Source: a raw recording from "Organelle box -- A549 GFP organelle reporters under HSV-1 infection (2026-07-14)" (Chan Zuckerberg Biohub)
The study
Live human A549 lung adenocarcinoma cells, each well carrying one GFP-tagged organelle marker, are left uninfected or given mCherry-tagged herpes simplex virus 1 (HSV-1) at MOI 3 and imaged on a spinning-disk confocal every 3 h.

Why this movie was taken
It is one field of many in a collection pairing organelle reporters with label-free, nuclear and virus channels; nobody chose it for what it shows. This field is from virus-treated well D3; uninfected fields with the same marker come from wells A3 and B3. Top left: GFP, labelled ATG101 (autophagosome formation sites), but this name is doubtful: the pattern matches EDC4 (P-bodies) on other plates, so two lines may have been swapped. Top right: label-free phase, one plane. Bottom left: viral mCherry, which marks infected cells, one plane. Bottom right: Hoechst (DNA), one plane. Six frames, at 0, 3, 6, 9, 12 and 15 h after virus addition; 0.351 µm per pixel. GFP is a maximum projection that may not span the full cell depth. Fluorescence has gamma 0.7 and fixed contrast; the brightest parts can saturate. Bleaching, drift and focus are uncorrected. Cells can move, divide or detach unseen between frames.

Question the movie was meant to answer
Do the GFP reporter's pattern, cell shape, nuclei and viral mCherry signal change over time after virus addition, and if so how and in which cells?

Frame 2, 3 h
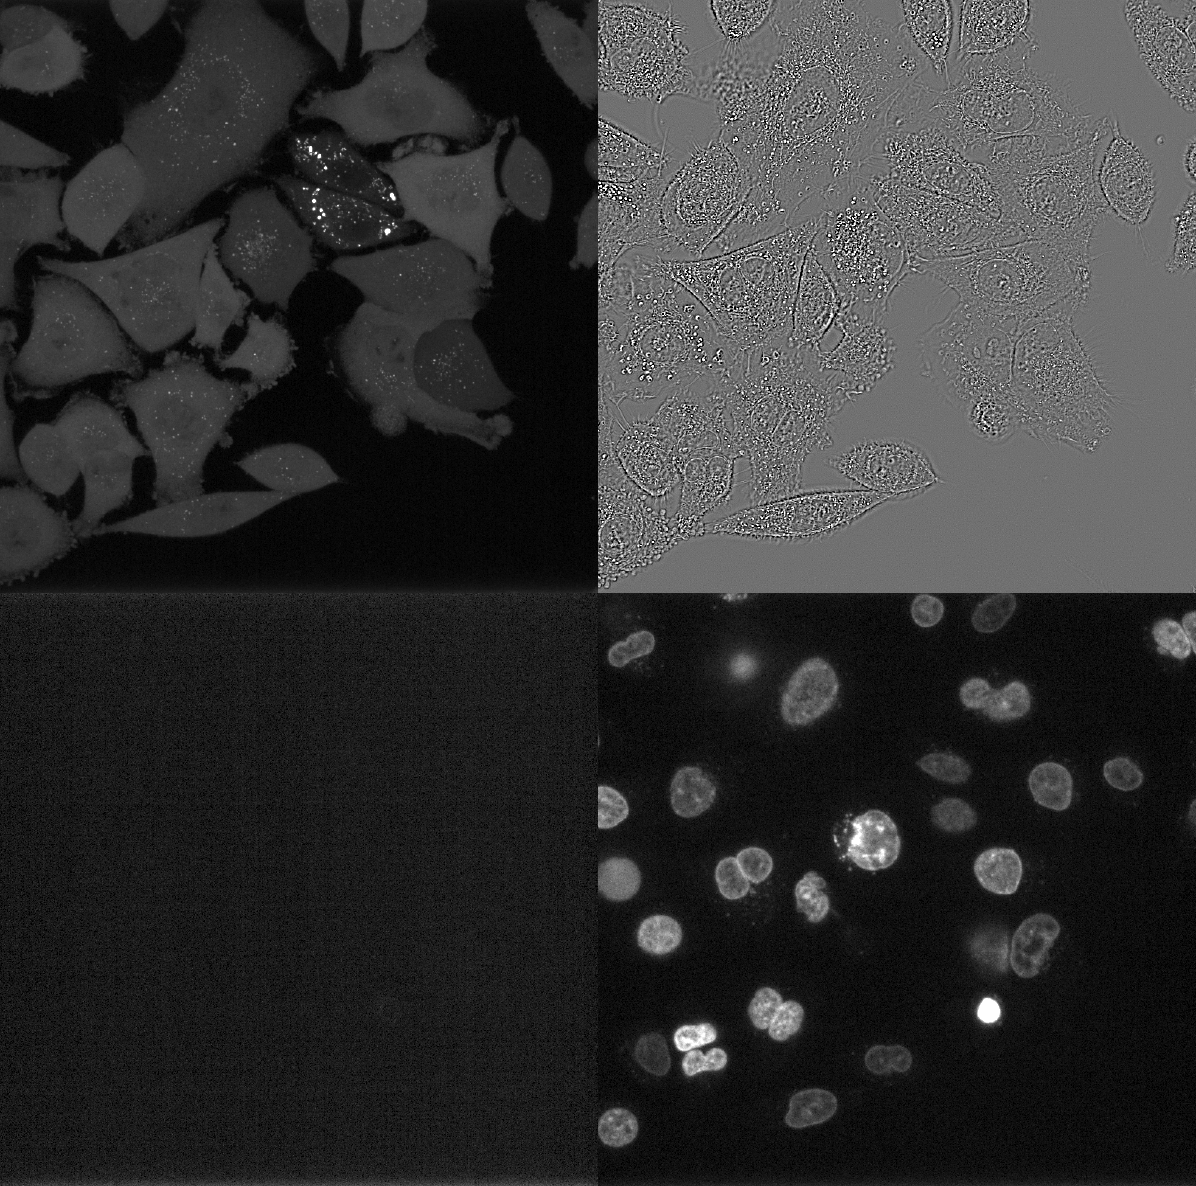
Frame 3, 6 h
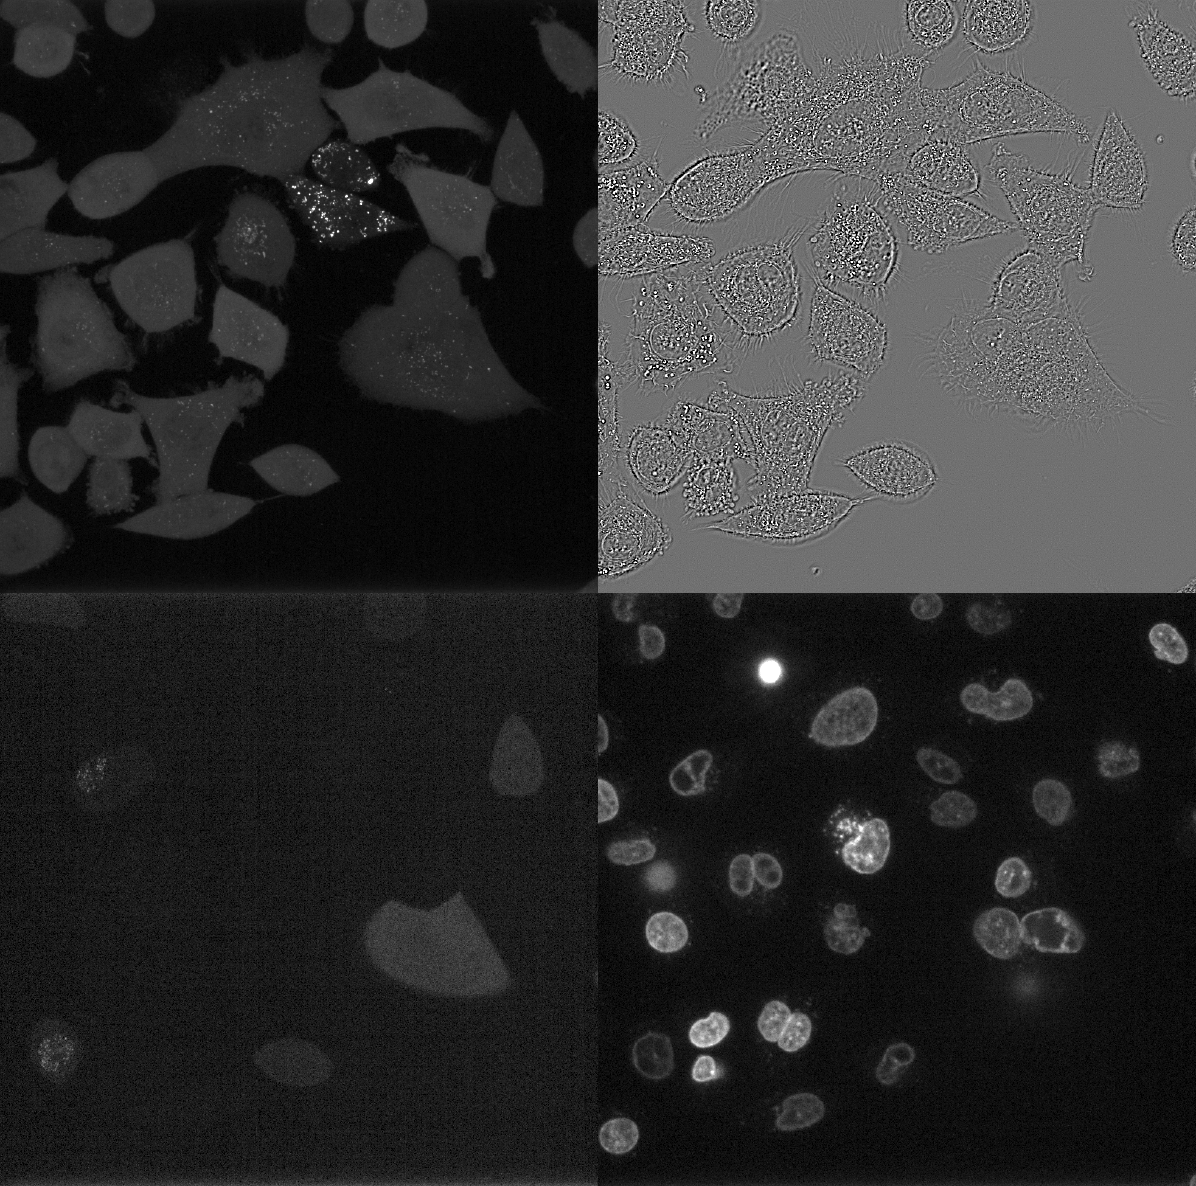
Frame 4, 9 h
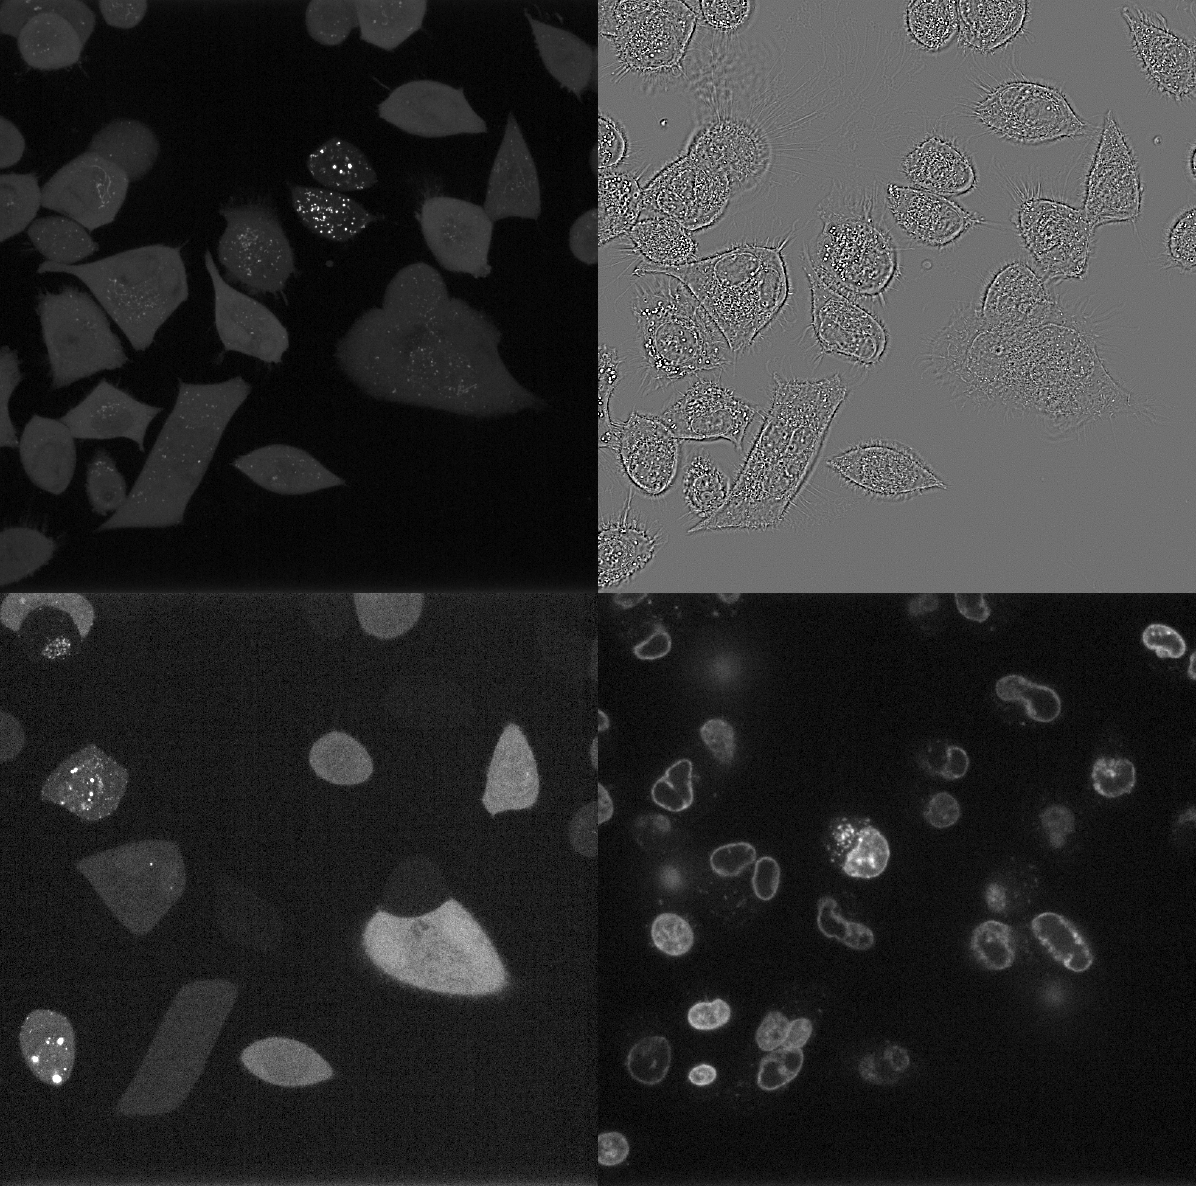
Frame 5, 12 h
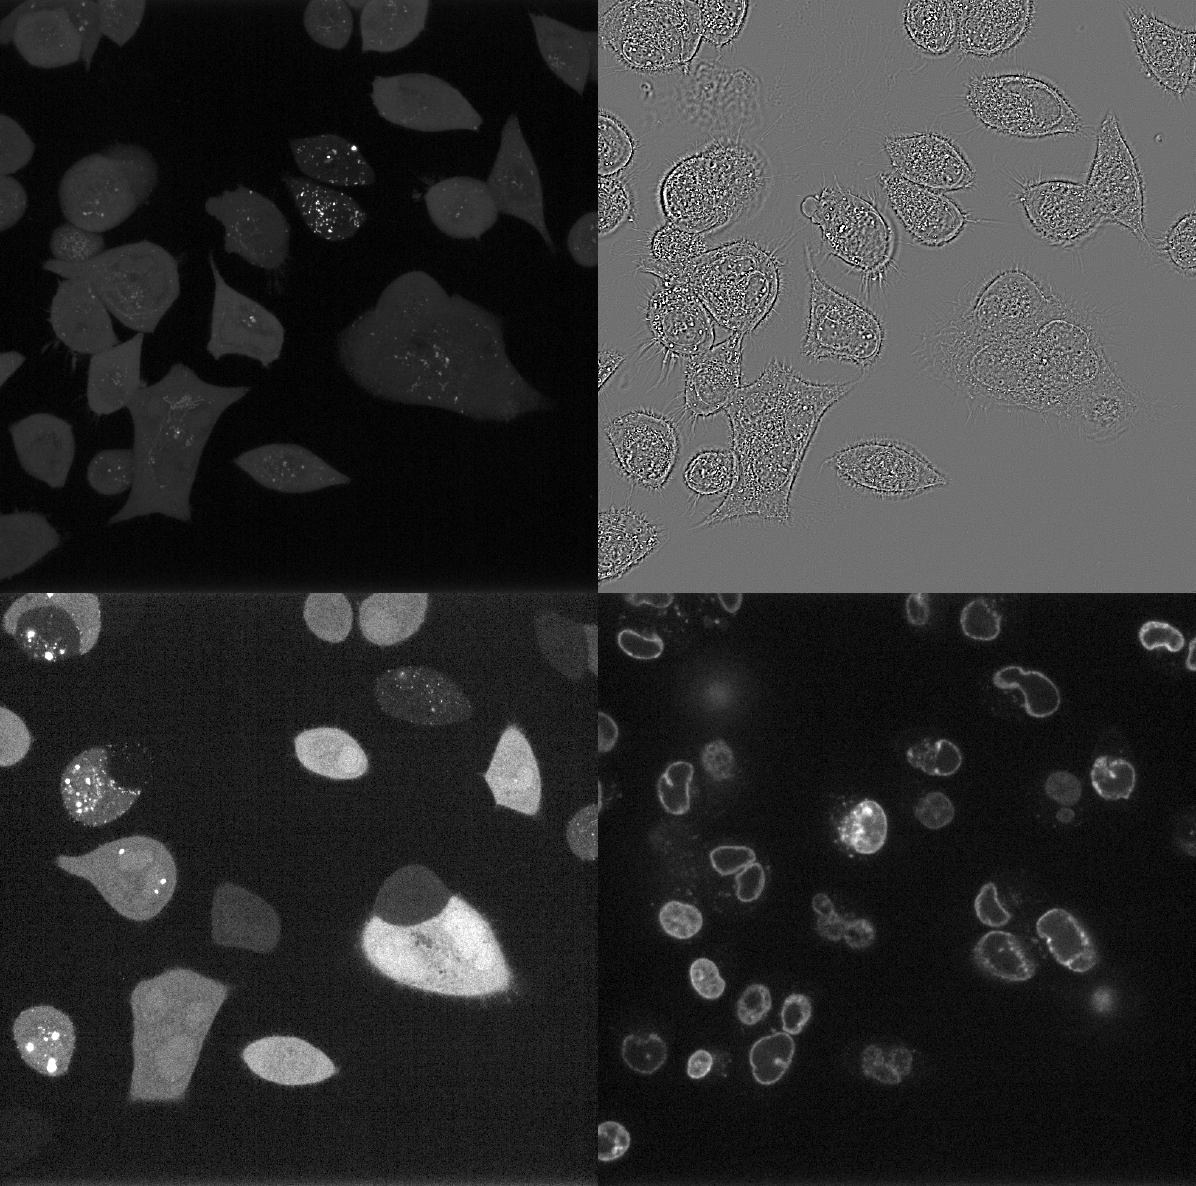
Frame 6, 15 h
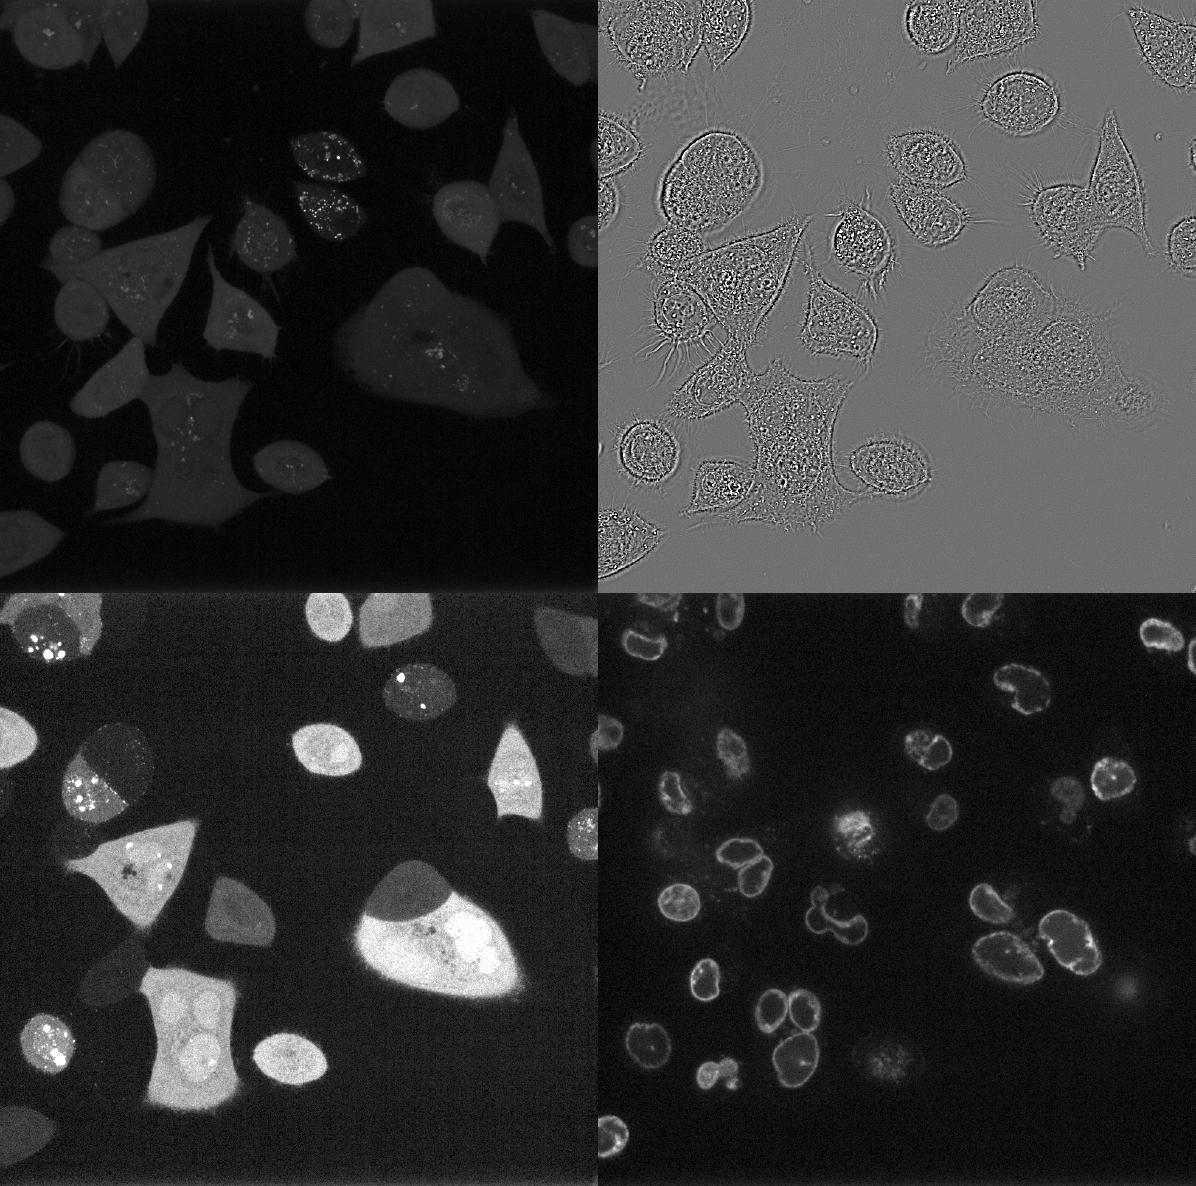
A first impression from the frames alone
Punctate and diffuse viral mCherry cells differ from onset, and foci do not track total signal. Frames: two cells show nuclear mCherry foci at 6 h when their total signal is barely above background, and the dumbbell-nucleus cell shows fine foci at 12 h over almost no diffuse signal. The large fused cell and several small cells become far brighter from 6 to 15 h with little or no focus formation. The polygonal two-nucleus cell is intermediate, with bright diffuse signal plus a few foci. Inference: a single concentration threshold for condensation predicts the opposite ordering, so a second variable is likely. Candidates are a mixed stock (tagged fusion versus free or cleaved mCherry), a block in capsid assembly or nuclear import in some cells, or aggregation of the tagged protein. The intermediate cell could be coinfected by two variants.

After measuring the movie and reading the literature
Two viral mCherry patterns, unrelated to brightness
In cells given the same red-tagged herpes virus, some show red specks in the nucleus while still dim and others are equally or more bright with smooth red and no detected specks, but specks cannot be ruled out once a cell is very bright, and the cause was not tested.

What the claim most needs, a test of cause, cannot be run here: there are no clones, blot, capsid stain or mCherry z-stack. The one indirect test, whether punctate cells cluster, was null and weak (2 neighbouring pairs, 1.25 expected).

What is seen is narrower than the first reader wrote. Some cells carry viral mCherry as nuclear specks while still dim; others are smooth through nucleus and cytoplasm. In dim, in-focus nuclei of four virus movies, 33 of 67 nuclei without specks were brighter than the median speckled nucleus of their own movie (24 speckled). Half is what no relation would give. So specks do not follow total brightness, but the reader's 'opposite ordering' is not general: in D3_5 speckled nuclei are the brighter ones.

In the main movie at 6 h two speckled cells stand at 28 and 59, and three smooth cells at 38, 59 and 87-96. Only the large cell exceeds both speckled ones. Specks of the same size injected into its nuclei were found 70-80% of the time, so a full scatter would have been noticed. At 9 h bright specks would be found about 55% of the time and faint ones almost never. By 15 h recovery is 2-10% and half of one nucleus is saturated. The late absence is untestable.

Both patterns occur in 3 of 3 other virus movies, covering two wells, and not in the one uninfected movie opened (2 false hits in 248 nucleus-observations). Of 56 nuclei with three or more positive frames, 32 never showed a speck and 9 had one at the first. By a slightly different rule, 13 of 61 gained specks after onset. With the intermediate cells, this speaks against two sealed classes.

The images are not projections: mCherry and Hoechst are single planes. A single plane can miss specks, and gamma, downsizing and saturation hide them in bright cells. These could produce the 12-15 h contrast but not the speckled cells themselves, nor easily the large cell at 6 h, whose nuclei are in focus.

By inference I favour a capsid-type fusion, perhaps mCherry-VP26, whose assemblies depend on partners or on the share of mCherry that is fusion. The record names no fusion. The nearest paper opened, PMC3432071, reports early nuclear aggregates of tagged VP26 in part of the cells. What remains is a smooth class beside it and the lack of relation to total signal. Whole-cell fill looks like free mCherry, so a mixed source is attractive; a stage difference remains open. This is reporter heterogeneity of a known kind, with a practical warning that total mCherry does not predict focus formation.

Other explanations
These overlap and do not sum to 100%.
1. Mixed stock (fusion virus plus virus making free or untethered mCherry), about 25% as the specific cause. For: whole-cell fill; 9 of 56 nuclei followed for at least three positive frames had a focus at the first one and 32 of 56 never had one detected; mixed plaque types in a pseudorabies VP26-fusion stock. Against: multi-focus neighbours no commoner than chance (2 pairs, 1.25 expected, p=0.36; low power); intermediates exist; 13 of 61 tracked nuclei gained foci after onset.
2. One virus, one time course, cells first seen at different stages, about 25%. For: of 61 tracked nuclei with an onset, 26 had foci: 2 before the onset threshold, 11 at it, 10 one frame later and 3 two frames later; late nuclear enrichment. Against: 35 of 61 never had foci detected, a number inflated by lost sensitivity and short follow-up; the large cell's 6 h nuclei.
3. Detection or display (one focal plane, saturation, noise rising with brightness), about 15% as the whole account. It explains much of the 12-15 h contrast, but not the large cell at 6 h.
4. One strict threshold in total mCherry: about 5-10%. The overlap of levels speaks against it; D3_5 is the one movie where focus-bearing nuclei are mostly brighter.
5. Debris or bleed-through: unlikely; one isolated hit in 0-3 h frames of virus movies and 2 of 248 in the control.

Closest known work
Nearest: PMC3432071 (opened in part): tagged VP26 forms nuclear aggregates; cells classed none/single/grainy/aggregate; aggregates in 25% of nuclei at 6 h, 70% by 10 h; depends on tag, cell type and stage. Same: early nuclear foci in a subset of cells. Differs: Vero cells, fixed. Left as new in what I read: a smooth whole-cell class alongside, in live A549 cells, with focus presence compared with total signal per nucleus.
PMC4664988 (opened in part): review with pseudorabies data; aggregation depends on expression and tag dimerisation; mixed plaque phenotypes in a fusion stock; capsid formation likened to phase separation. Differs: no diffuse-versus-punctate cells in the passages read.
PMC11915863 (opened in part): mCherry-VP26 HSV-1 and a separate free-mCherry HSV-1. Same: both reporter kinds exist. Differs: used separately, in skin and Vero cells.
PMC5977239 (opened in part): says earlier fusions aggregated and some reverted to non-fluorescent virus; its HSV-2 fusion occasionally filled whole rounded cells. Differs: HSV-2, no per-cell dynamics.
PMC7948757 (opened in part): cells at one time differ in infection stage; VP26-eYFP also used. Not about aggregation.
PMC12716837 (opened in part): VP26 puncta as capsids or clusters.
PMC5161387 (abstract opening only): viral gene expression scales with genomes initiating infection, an ordinary source of unequal brightness.

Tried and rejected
First pixel script failed on image shape; first injection test gave no output (redone in 28); the a check script ended in an error after its clustering and level results, with the remaining count rerun in 35.
First multi-focus level against highest focus-free level (medians 91, n=27, and 207, n=89; p=0.04) was not relied on: the second is a maximum over time and detection falls with brightness, both biased towards the finding.
Nuclear-to-cytoplasm ratios not used: the ring falls outside small cells. Late focus fractions in bright cells rejected for saturation. Clustering null.
Share with at least 2 foci across levels 15-50, 50-100, 100-200, 200-400 and above 400: 15, 24, 26, 14 and 15%: roughly flat, with the fall at high level expected from lost sensitivity.
Injection was done only in main-movie nuclei, so sensitivity in the other movies is assumed. p values are descriptive.

